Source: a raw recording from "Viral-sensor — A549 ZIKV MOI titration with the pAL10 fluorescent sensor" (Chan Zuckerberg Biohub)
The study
Live A549 human lung adenocarcinoma cells carrying a fluorescent Zika-virus sensor were filmed on a Dragonfly confocal: one uninfected well (03) and wells given Zika virus at MOI 5 (04), 1 (05) and 0.2 (06), 16 fields each. The collection is part of a viral-sensor timelapse effort.

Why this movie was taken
It is one uninfected field, a baseline for the infected wells. Left: sensor fluorescence (white = pAL10). Right: label-free phase of the same field, one plane. From general knowledge, not the record, such sensors are anchored in the endoplasmic reticulum and move into the nucleus once cut by viral protease. There is no separate nuclear or cell marker. 100 frames, 30 min apart, 0 to 49.5 h after the first frame; time since infection in the experiment is not recorded. 0.412 µm per pixel. Fluorescence is a projection that may miss part of the cell depth, shown at fixed contrast with gamma 0.7; bright parts can saturate. Bleaching, drift and focus are uncorrected. Fields of one well may overlap, so they are not independent replicates.

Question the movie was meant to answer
Without added virus, where is the sensor signal within cells, and do its distribution and brightness, or the cells' number, shape and behaviour, change over time?

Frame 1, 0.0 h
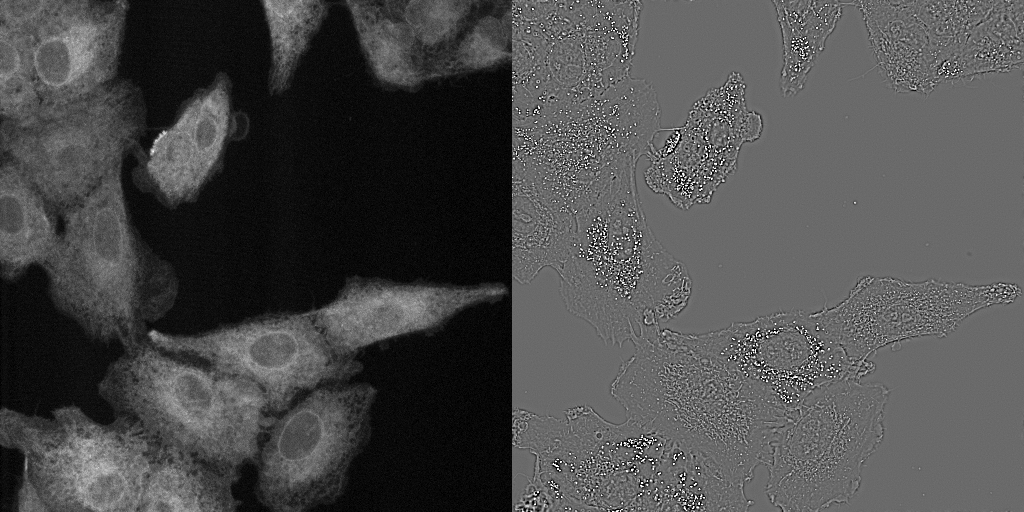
These A549 cells, a lung adenocarcinoma line, hold the sensor in its uncut state. Sensors of this type are generally anchored in the endoplasmic reticulum (ER), where Zika virus replicates, and release a fluorescent fragment into the nucleus once the viral protease cuts them (a comparable design: PMC9640912). Without added virus there should be no protease, so this field tests whether the sensor stays put by itself while cells crawl, grow and divide for two days.

The sensor now fills the cytoplasm as a fine mesh, thinning toward the cell margins, and traces a bright rim around several nuclei, as expected because the outer nuclear membrane is continuous with the ER. Nuclei are dimmer than the surrounding cytoplasm but not empty; ER above and below them in the projection could account for this, as could a little free fluorophore. Expression varies modestly between cells.

Roughly 17 cells, several cut by the field edge, are spread and attached, with open substrate left to colonise. Elongated cells extend tapered processes. A small island standing apart holds two nuclear outlines, one sharp and one faint, so it is either binucleate or two small cells pressed together, perhaps recent daughters; its rounded membrane protrusions and bright puncta could reflect post-mitotic respreading, stress or simply active edge remodelling. Refractile granules crowd around some nuclei, probably lipid droplets or other vesicles. No cell is clearly in mitosis.

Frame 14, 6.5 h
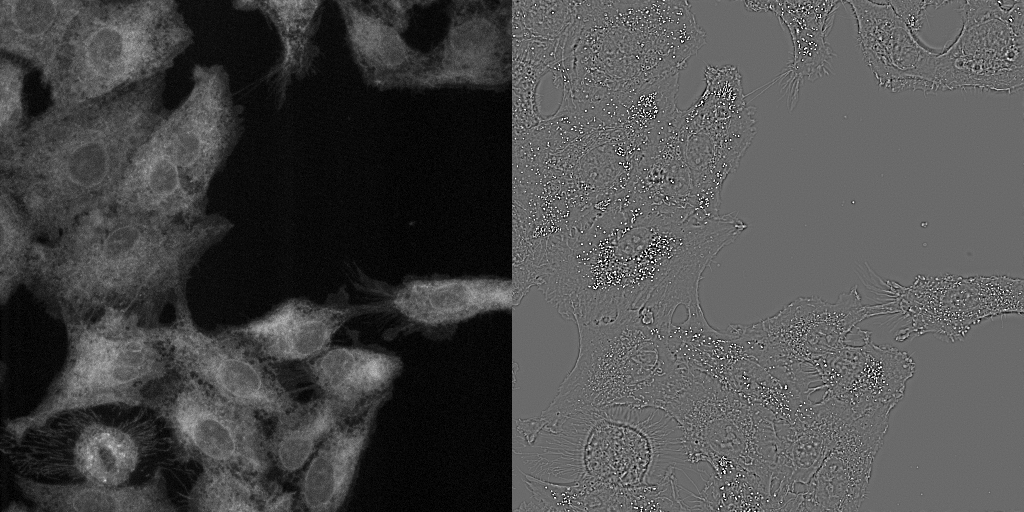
These uninfected cells divide repeatedly, and the sensor keeps its ER pattern between divisions. At 0.5 h a lower cell has lost its nuclear rim and the sensor surrounds an irregular dark zone, consistent with condensed chromosomes excluding ER; it is two bodies on retraction fibres at 1.0 h, and both daughters have rimmed nuclei by 1.5 h. The elongated cell beside the open substrate repeats this: patchy sensor around dark zones at 2.5 h, a compact body at 3.0 h and two small cells with nuclei at 3.5 h. Its neighbour's nucleus is mottled at 3.5 h, two compact granular bodies stand there at 4.0 h, and respreading daughters show nuclei by 4.5 h. Now another cell is rounded on radial retraction fibres without a rim, its sensor surrounding a dark central bar, consistent with a metaphase plate.

Interphase nuclei remain dimmer than the cytoplasm, with rims intact, so there is no sign of cleavage. During mitosis, however, envelope breakdown removes the nuclear boundary the readout depends on.

The small island shows a boundary between its two nuclei at 0.5 h, so it is probably two cells, plausibly young sisters. They have joined their neighbours, lost their rounded protrusions and spread, which weakens the stress reading.

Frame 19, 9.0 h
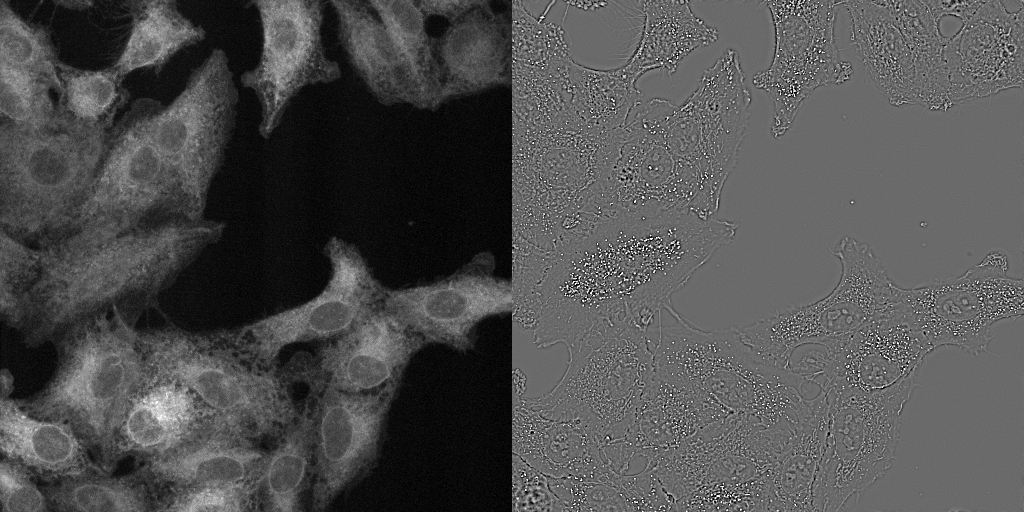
These uninfected cells rebuild the sensor's nuclear boundary soon after division. The rounded cell had split into two compact bodies by 7.0 h, confirming the metaphase reading. Both daughters were respreading by 7.5 h, and each now has a dim, rimmed nucleus. ER has therefore re-enclosed the nuclei without obvious trapping of sensor inside. One daughter keeps a dense sensor patch beside its nucleus, probably ER piled in a still-thick cell rather than new expression.

An upper cell repeats the sequence: rounded on retraction fibres at 8.0 h, two bodies at 8.5 h, spreading now. At the open substrate, the elongated cell and its neighbour have closed their gap by extending toward each other.

The large granule-rich cell loses its visible nuclear outline after 7.0 h as granules gather centrally. It stays spread and shows no nuclear excess, so overlying ER or a shifted nucleus probably hides the boundary, rather than sensor cleavage. The paired nuclei of the former island still travel together, which closely joined sister cells would do as well as a binucleate cell.

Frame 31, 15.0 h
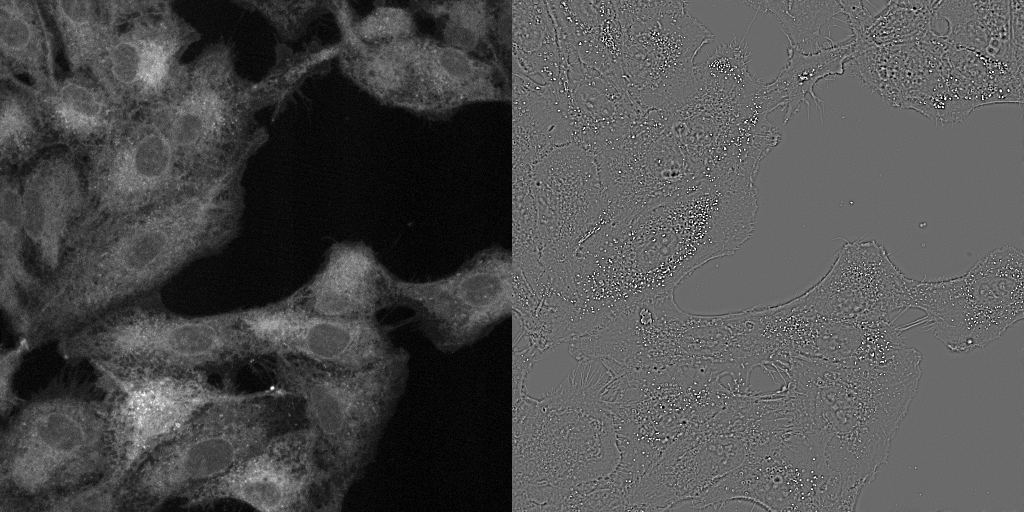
These uninfected cells divide and pull on one another without the sensor filling their nuclei. A cell near the upper margin rounds around a dark centre at 10.5 h, consistent with chromosomes excluding ER; two bodies stand there at 11.0 h and show dim nuclei by about 11.5 h. The large dim cell at the opposite margin loses its nuclear outline to irregular dark patches at 12.5 h while its edge withdraws along fibres, is a compact body without a nucleus at 13.0 h, and is replaced by cells with rimmed nuclei from 13.5 h, two of them soon lying side by side: another division.

The granule-rich cell shows its dim nucleus again by 13.0 h as its granules spread toward one side, supporting the earlier reading that its boundary was hidden, not lost. The bright cell beside the lower group has stayed bright for six hours and become more punctate, so residual post-division thickness no longer explains it well. Higher expression or sensor gathering in vesicles or condensed ER is possible. Its nucleus is now obscured, so it cannot be scored.

An upper cell reaches the paired-nucleus group by 12.0 h, then moves its body away, stretching its tail into a thin, beaded strand by 14.5 h. Several nuclear rims look fainter, but focus or bleaching could contribute.

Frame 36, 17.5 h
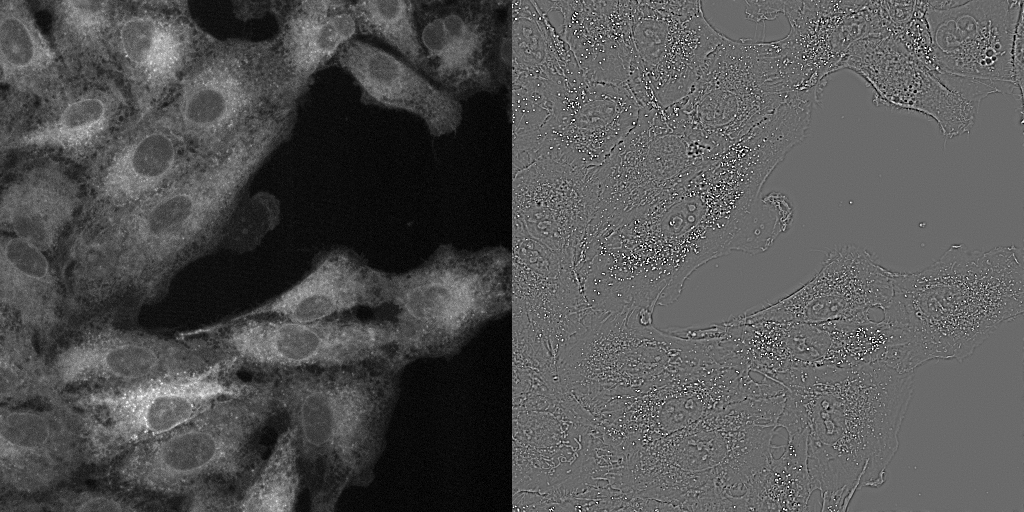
These uninfected cells use the interval to spread, and the sensor stays outside their nuclei. The bright cell in the lower group can be scored again: by 16.5 h it has flattened and elongated, showing a dim nucleus with a strong rim. Its high signal is therefore cytoplasmic, with no sign of cleavage. The rims that looked fainter at 15.0 h are now crisp in several cells, so focus or cell thickness explains that fading better than bleaching.

The paired nuclei separate to about 29 µm, roughly twice their spacing at 7.5 h, each with its own perinuclear sensor halo. That settles them as two cells, probably sisters, rather than one binucleate cell.

The granule-rich cell pushes small lobes onto the open substrate at 17.0 h and a broad, ruffled lamella by 17.5 h. The lamella carries little sensor, probably because actin-driven protrusion is thin and ER follows later. Above it, the thin strand thickens into a broad cell bridge by 16.0 h, and a neighbour then extends into the open space. The lower-left gap closes by 17.5 h as its bordering cells spread. No cell visibly rounds up for division in this interval.

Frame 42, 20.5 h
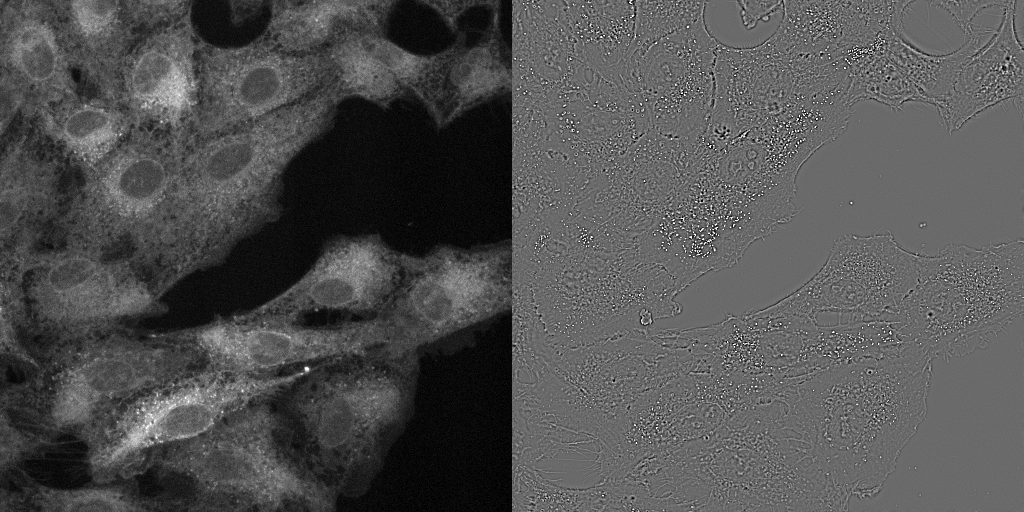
These uninfected cells are dividing again, and the sensor stays cytoplasmic in every interphase nucleus that can be scored. The elongated cell at the upper margin withdraws at 18.0 h, is compact and refractile at 18.5 h, and is two bodies joined by a narrow bridge at 19.0 h. Both are spreading by 20.0 h, but their nuclear boundaries are not yet clear, so sensor exclusion cannot be judged in them.

The bright cell gathers more puncta along one flank by 18.5 h, then stretches into a spindle whose nucleus stays dim and rimmed. The puncta could be sensor in vesicles or lysosomes, or condensed ER; without a second marker they cannot be identified, but they do not mimic cleavage.

The granule-rich cell's lobe has gone by 18.0 h, yet its margin later reaches similar ground with sensor nearer the edge, consistent with ER following protrusion. A neighbour pushes into the inner corner of the open space, while the lower-left gap reopens, crossed by thin fibres, as bordering cells pull apart.

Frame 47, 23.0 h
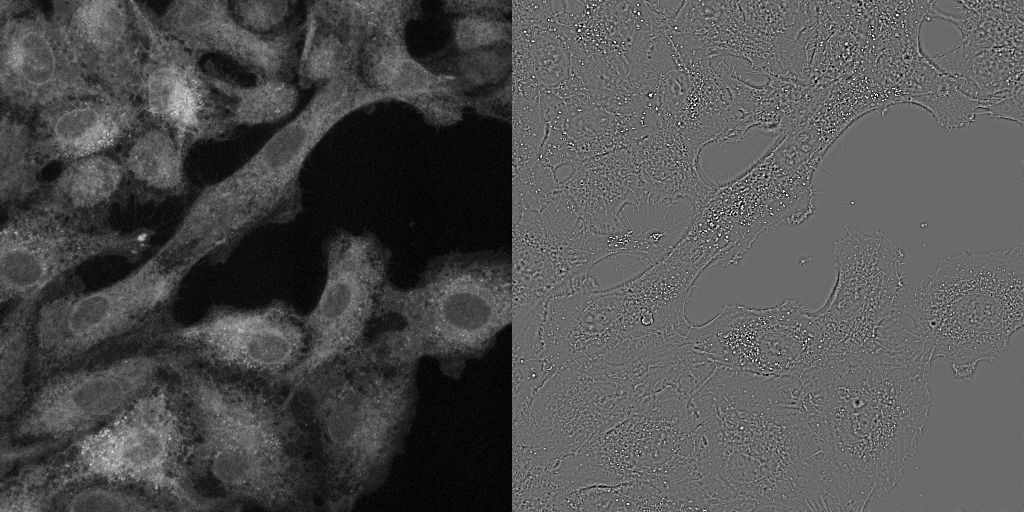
The two probable sisters of the former island enter mitosis almost together, and the sensor's nuclear boundary goes with it. Their nuclei have drawn some 65 µm apart but can be followed without a break, and both are dim at 22.0 h, though one already looks mottled, perhaps from condensing chromatin. By 22.5 h both have lost their rims and pulled in their margins, and coarse sensor patches surround irregular dark zones, consistent with ER excluded from prometaphase or metaphase chromosomes. By 23.0 h the lower one is two compact bodies; the upper has shrunk to a compact body, with a second body nearby that is probably its other daughter. Sisters often share cycle timing, so common descent is the simplest explanation, although their birth precedes the movie. The lower cell's daughters look almost uniformly filled, with no resolved nuclei. Overlying ER in thick cells could cause this, so they should not yet be scored as cleavage.

Their retraction opens fibre-crossed gaps beside the granule-rich cell, which narrows into a strap, probably under tension between its remaining attachments; its nucleus stays dim. The bright cell broadens from a spindle into a polygon, keeping its puncta and nuclear rim, so shape change alone has not moved sensor into the nucleus.

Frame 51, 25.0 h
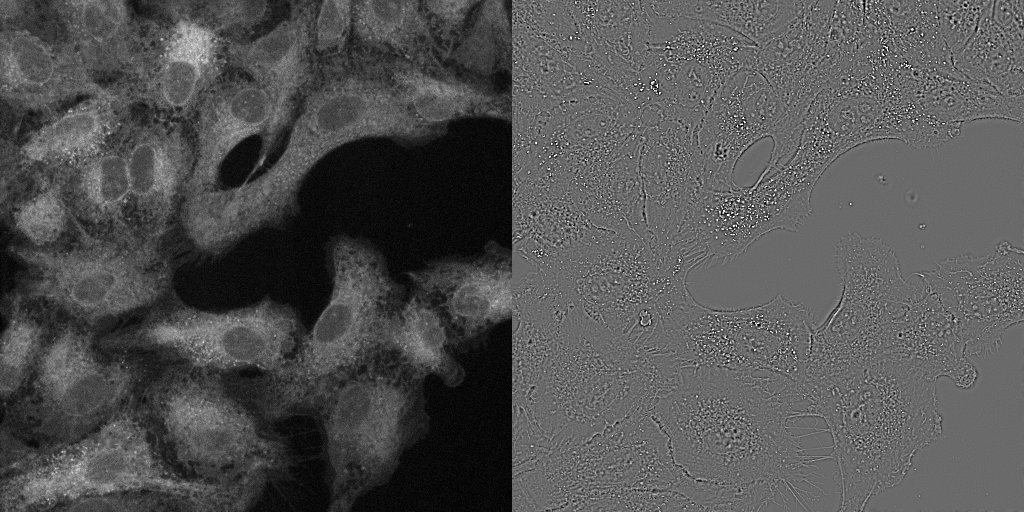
These uninfected cells leave mitosis with the sensor outside their nuclei again. The lower pair of daughters that looked uniformly filled at 23.0 h has dim, rimmed nuclei by 23.5 h, so that filling was transient and not evidence of cleavage. Their nuclei enlarge and come to lie almost touching, with a phase boundary between them that favours two cells. The compact upper cell also regains its rim, with dense sensor beside the nucleus; another nearby body that spreads may be its sister.

Two more cells, at opposite margins, have rimmed nuclei at 23.5 h and are compact at 24.0 h, with dark zones consistent with condensed chromosomes excluding ER. The one beside the open substrate is two bodies by 24.5 h and has rimmed daughter nuclei by 25.0 h. The other probably divides too, but one presumed daughter lies near the field edge.

The granule-rich cell retracts its tail from its lower neighbour, leaving fibres, while its nucleus moves the opposite way, probably as rear adhesions release.

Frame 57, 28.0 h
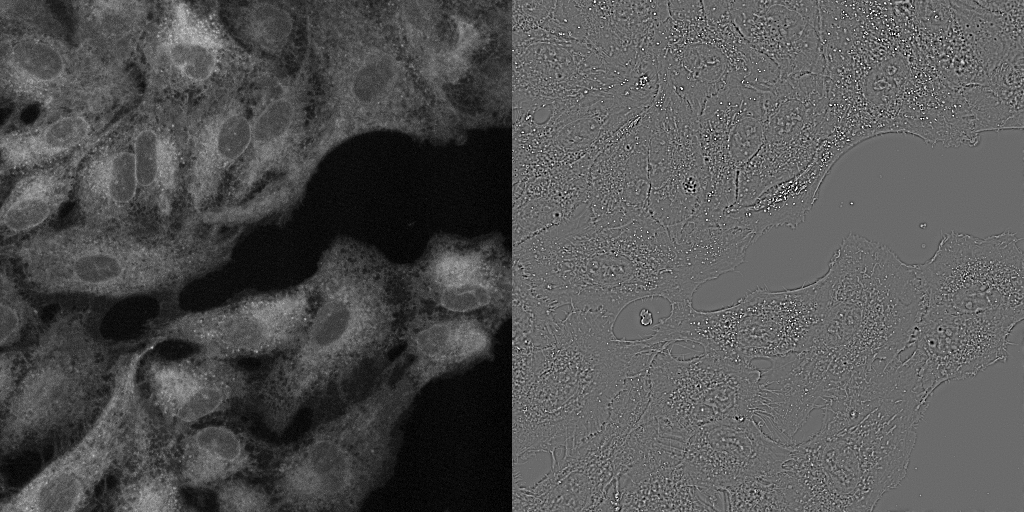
One more uninfected cell completes division, and its daughters again exclude the sensor from their nuclei. The spread cell in the lower group has rounded and lost its nuclear rim by 25.5 h. At 26.0 h it is compact on retraction fibres around an irregular dark zone, consistent with condensed chromosomes excluding ER. Two bodies are present at 26.5 h and dim, rimmed nuclei are clear by 27.0 h, so the unscorable period lasts roughly an hour or so. The upper daughter keeps a dense sensor patch beside its nucleus, which is already notched.

The neighbour below extends a tapered process through the vacated space, reaching the process of the cell above by 28.0 h. Rounding probably frees substrate that neighbours then use.

The granule-rich cell's nucleus advances while its trailing strap narrows; the enclosed gap beside it closes by 26.0 h, and a neighbour spreads along the margin. The very bright upper cell, a daughter of the 8.5 h division, still holds the dense patch it has carried since about 14 h. Its nucleus, pinched beside the patch at 23.5 h and oval from 24.0 h, is notched again. A patch that outlasts respreading by so long suggests stable juxtanuclear ER or other membrane accumulation, rather than only post-mitotic thickness.

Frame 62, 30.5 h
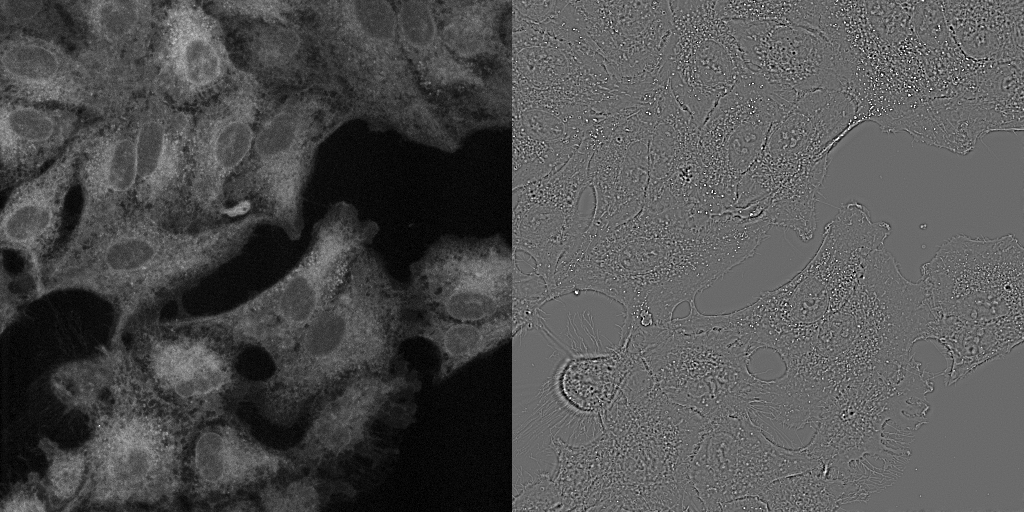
Mitosis again loosens this uninfected sheet. The tapered cell in the lower group still spans to its neighbour at 29.5 h but has withdrawn its process by 30.0 h, when a refractile round body stands near its base. Two small bodies there now suggest division, though the field edge hides part of it. The neighbour above still has a dim nucleus at 30.0 h, yet by 30.5 h has collapsed into a round body on radial fibres with no clear nuclear rim, probably early mitosis. Its retraction opens the large gap. A lower marginal cell contracts around an irregular dark zone at 30.0 h, as expected for chromosomes excluding ER; its lobed margin is now spreading, but its nuclei are unresolved.

The granule-rich cell moves away and its strap shortens into a bright, isolated-looking piece by 30.0 h, perhaps cytoplasm torn from the stretched rear. A neighbour advances onto the vacated edge. The two dense-patch cells now differ: the upper one's nucleus is oval again by 28.5 h, so its notch was dynamic, whereas the lower-group daughter's nucleus is deeply lobed beside its patch. Scorable interphase nuclei still exclude the sensor.

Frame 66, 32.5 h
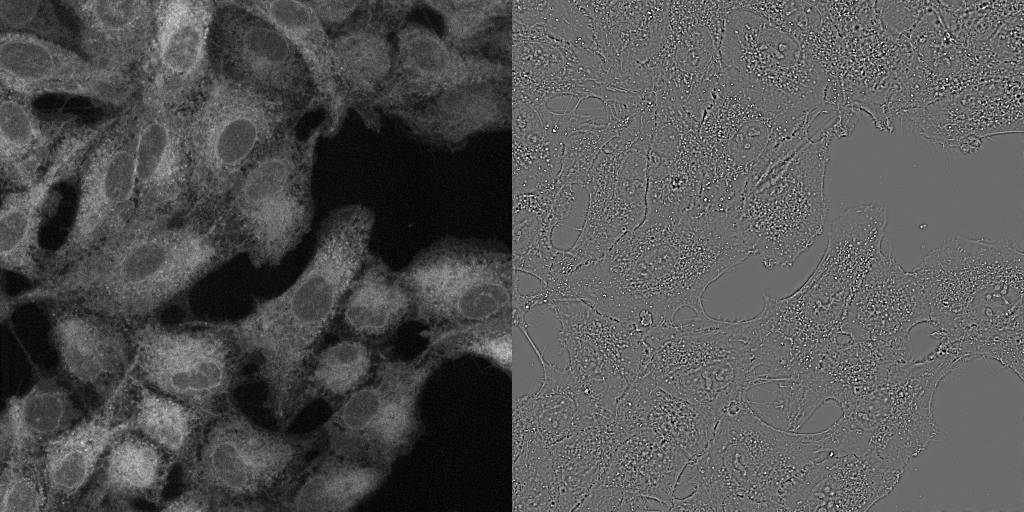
These uninfected cells pass through a cluster of divisions, with the sensor again excluded from nuclei that can be scored. The round cell on radial fibres is two bodies by 31.0 h, confirming mitosis; its daughters respread into the gap, and the lower one now has a dim, rimmed nucleus. Two neighbours still have interphase-like nuclei at 31.0 h, but by 31.5 h both hold coarse sensor patches around dark zones, consistent with condensed chromosomes excluding ER. Both are paired bodies at 32.0 h. The pair nearer the open substrate already has rimmed nuclei, placing envelope loss and recovery within about 1.5 h; the brighter pair remains compact and cannot yet be scored.

A daughter-like cell at the lower margin, unresolved at 30.5 h, also shows a dim nucleus. The bright strap remnant disappears by 32.0 h, either reabsorbed or detached, so the torn-cytoplasm reading stays unproven. The lower-group dense-patch daughter's nucleus stays deeply indented but rimmed, so altered nuclear shape has not admitted the sensor.

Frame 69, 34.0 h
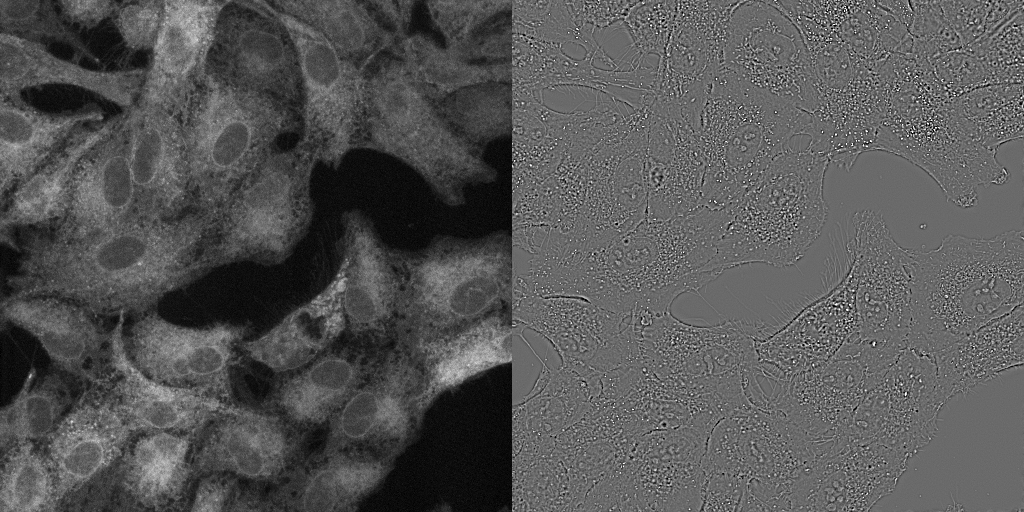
Another uninfected cell enters mitosis, and its neighbour is left holding the contested edge. The elongated cell at the open substrate has a dim, rimmed nucleus at 33.5 h. By 34.0 h the rim is gone, coarse sensor patches surround an irregular dark zone, and its margin has withdrawn across a fan of retraction fibres, consistent with early mitosis and ER excluded from condensing chromosomes. The adjacent young daughter, small with a notched nucleus at 32.5 h, stretches along it and now occupies the tip; its nucleus has enlarged and smoothed, still excluding the sensor.

At the upper margin, a cell is round around a dark centre at 33.5 h and two compact bodies stand there at 34.0 h, probably daughters. Both members of the brighter pair that could not be scored show rimmed nuclei by 33.0 h; in one, dense cytoplasm then partly hides the boundary again, so it cannot be scored securely now.

Across the open space, a cell pushes out a pointed lamella. The lower-group dense-patch daughter's nucleus remains deeply lobed but rimmed.

